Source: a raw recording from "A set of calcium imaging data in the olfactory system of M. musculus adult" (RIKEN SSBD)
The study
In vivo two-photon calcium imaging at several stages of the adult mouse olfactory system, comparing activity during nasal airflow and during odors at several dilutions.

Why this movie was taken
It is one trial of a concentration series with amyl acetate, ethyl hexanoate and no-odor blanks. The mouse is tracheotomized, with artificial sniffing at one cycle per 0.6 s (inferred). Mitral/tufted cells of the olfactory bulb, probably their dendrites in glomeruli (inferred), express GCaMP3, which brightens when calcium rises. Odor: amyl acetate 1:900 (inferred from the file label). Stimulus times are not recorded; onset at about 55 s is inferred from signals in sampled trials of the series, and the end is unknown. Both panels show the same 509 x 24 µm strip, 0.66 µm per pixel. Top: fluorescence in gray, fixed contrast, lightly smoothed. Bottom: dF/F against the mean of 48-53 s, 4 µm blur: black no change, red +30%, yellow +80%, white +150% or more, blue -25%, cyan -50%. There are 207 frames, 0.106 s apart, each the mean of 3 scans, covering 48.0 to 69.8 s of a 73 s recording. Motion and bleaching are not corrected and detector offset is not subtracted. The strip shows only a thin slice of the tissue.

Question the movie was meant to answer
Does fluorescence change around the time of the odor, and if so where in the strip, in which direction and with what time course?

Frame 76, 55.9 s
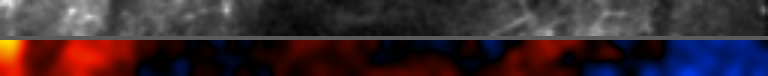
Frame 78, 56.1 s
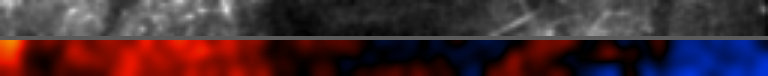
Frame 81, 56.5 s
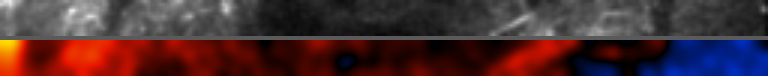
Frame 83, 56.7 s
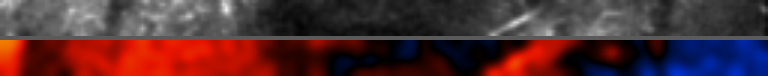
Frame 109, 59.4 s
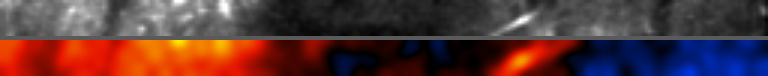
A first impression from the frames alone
During odor, two neighbouring glomerular territories pulse nearly half a sniff apart, though they pulsed together on airflow alone. Frames: the two territories alternate, with the extreme end falling while the adjoining patch rises (56.1, 56.7 s) and the adjoining patch high while the extreme end is low (59.7, 60.4 s). My notes measured a lag of about 0.4 s in a 0.6 s cycle, near-synchrony before odor, and the same lag at two weaker dilutions but not in the blank. Known: glomeruli can differ in inhalation-linked timing. Inference: the odor moves a whole tuft population to a new sniff phase instead of enlarging the airflow pulse, so neighbouring outputs could be separated in time. A lag that holds across dilutions would be a concentration-tolerant timing code. Slow receptor kinetics, slow local excitation or phase-locked inhibition could each cause it. Because the signal is cyclic, a 0.4 s lag cannot be told from a 0.2 s lead without a sniff trigger.

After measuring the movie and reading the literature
Odor pushes two neighbouring glomeruli into opposite rhythm
In one mouse, two olfactory bulb patches that pulse together with each artificial sniff of clean air pulse almost in opposition while amyl acetate is present, by nearly the same amount in one trial at each of three dilutions, and not in one blank or one trial of another odor.

Limits first. There is no pump trace, no varied sniff period, no receptor or inhibition measurement, and one trial per condition in one mouse. The phase change is seen; its cause and any coding role are untested.

With clean air, the extreme left end of the strip (E) and the large patch beyond the dark border (P2) pulse together at the 0.60 s artificial sniff. In the three amyl acetate movies 30 of 30 pre-odor cycles lie within 100 ms. During odor P2 trails E by 250-450 ms in 22 of 22 cycles, in 3 of 3 dilutions; in one blank and one ethyl hexanoate trial 0 of 16 cycles do. Mean lags are 390, 378 and 387 ms, equivalent to leads of about 210 ms.

Could processing have made it? Averaging three scans gives 5.7 samples per cycle, ample for a 1.67 Hz rhythm, and cannot act in one odor only. A different detrending gives 375-392 ms. Phase is uniform within P2, unsaturated pixels agree, and sniff-locked motion near E and P2 is small in odor. The thin strip and 48-69.8 s excerpt limit the sample, and blur could mix E with out-of-view tissue at the strip's edge, but neither explains the odor specificity. A strongly driven patch in ethyl hexanoate moves earlier, so calcium load alone does not delay phase.

The reader's account needs changing: both patches move, P2 about 255-275 ms later and E about 100 ms earlier, with E's advance partly outlasting the odor. P2's shift is close to inversion. In the first odor cycle of all three trials P2's airflow pulse is missing while E jumps, and P2 rises later in that cycle. This favours lost early pulse plus late excitation over a lead, but inhibition and reduced input remain open: waveforms are nearly sinusoidal and offset behaviour is mixed.

"Concentration-tolerant" is supported only as a stable phase difference over a nominal nine-fold range in one pair. P2's amplitude is also nearly constant there, so timing is not shown to be more stable than rate.

The source is very probably Iwata et al. 2017, whose title states odor phase coding (inferred; cited; not read). The nearest paper I opened, PMC8059884, reports glomerulus- and odor-specific input latencies. The synchrony-to-antiphase pair was not found in what I read: a vivid case of a known kind. A decisive test is receptor-axon imaging in these glomeruli with a recorded pump signal and varied sniff period.

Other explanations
1) Phase-locked inhibition inverting a tonic odor drive, with no late excitation. For: shift of 155-165 degrees; missing first pulse in 3 of 3 trials; after the last pulse the usual trough is missing in 2 of 3 trials (fall after 3 samples -0.12 and -0.18, against about -0.35). Against: not in Aa8100 (-0.35), and the ethyl hexanoate patch P5, which is not inverted, also falls slowly at the end (-0.49 against about -0.7). About 0.3.

2) Receptor input: late excitation, or receptor neurons losing their airflow response, inherited by P2. For: glutamate imaging finds glomerulus- and odor-specific onset latencies of about 190-450 ms and attributes much output timing to input. Overlaps with the favoured explanation; about 0.5 as the origin, untested.

3) Sniff-locked motion or scan artefact. Against: motion in this part of the strip 0.16 px or less during odor, uniform phase within P2 and sharp borders, absent in blank and ethyl hexanoate. For: pre-odor vertical motion reached 0.32 px in the right part of Aa900, but not in E or P2. Below 0.03.

4) GCaMP3 saturation or slow kinetics. Against: ethyl hexanoate drives P5 to about +200% with an EARLIER phase (-20 against +97 ms). Below 0.05.

5) Odor valve changing the rhythm. Against: M and D stay within about 50 ms of their pre-odor clock phase during amyl acetate, and the blank's valve-locked response comes without P2 inversion. Below 0.05.

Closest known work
Nearest paper opened: PMC8059884 (passages read): glutamate and calcium on mitral/tufted dendrites; glomeruli activated by one odorant differ in onset latency, and one glomerulus differs between odorants. Same: glomerulus- and odor-specific timing. Differs: latency analysis at 0.25 Hz inhalation. Left as new: one pair that is synchronous in clean air and near antiphase in odor over three dilutions, with the airflow pulse missing from the first odor cycle; not found in the passages read.

Iwata et al. 2017 (inferred source; not opened): odor phase coding on an airflow rhythm; very probably the same phenomenon in the same data, which could leave nothing new.

PMC7378796 (opened): putative mitral cells ADVANCE spikes with odor; putative tufted cells keep baseline timing with early hyperpolarization. E's advance resembles the former; P2's large late shift matches neither.

PMC6597857 (passages read): inhalation-linked latencies vary beyond input; phasic suppression uncommon.

PMC12236928 (passages read): earliest glomeruli are concentration-stable, later responses vary with concentration. Here the late patch is also stable over a nominal 9-fold range.

PMC3610170 (passages read): sniff-locked two-photon glomerular signals in anesthetized mice; no antiphase pair in the passages read.

PMC13116878 (passages read): airflow responses in about half of glomeruli, citing the source.

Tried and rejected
Waveform asymmetry as a test of delay against inversion: both nearly sinusoidal, uninformative. Missing trough at offset as a sign of active suppression: 2 of 3 trials, and the non-inverted control patch also falls slowly, so not used. Saturation, motion, repeated frames, detrending filter and loss of the sniff clock: measured and rejected as causes. "Only one population moves": rejected, since E also advances by about 0.1 s. A quiet blank: rejected, since D and P1 respond at onset in it, but the E-P2 lag does not change. My first draft's wording that P2 rises only after E's first peak was too strong: raw P2 creeps up 0.03-0.07 before or at that peak; replaced by the airflow-subtracted test. An earlier script failed on syntax and was rerun as a check.

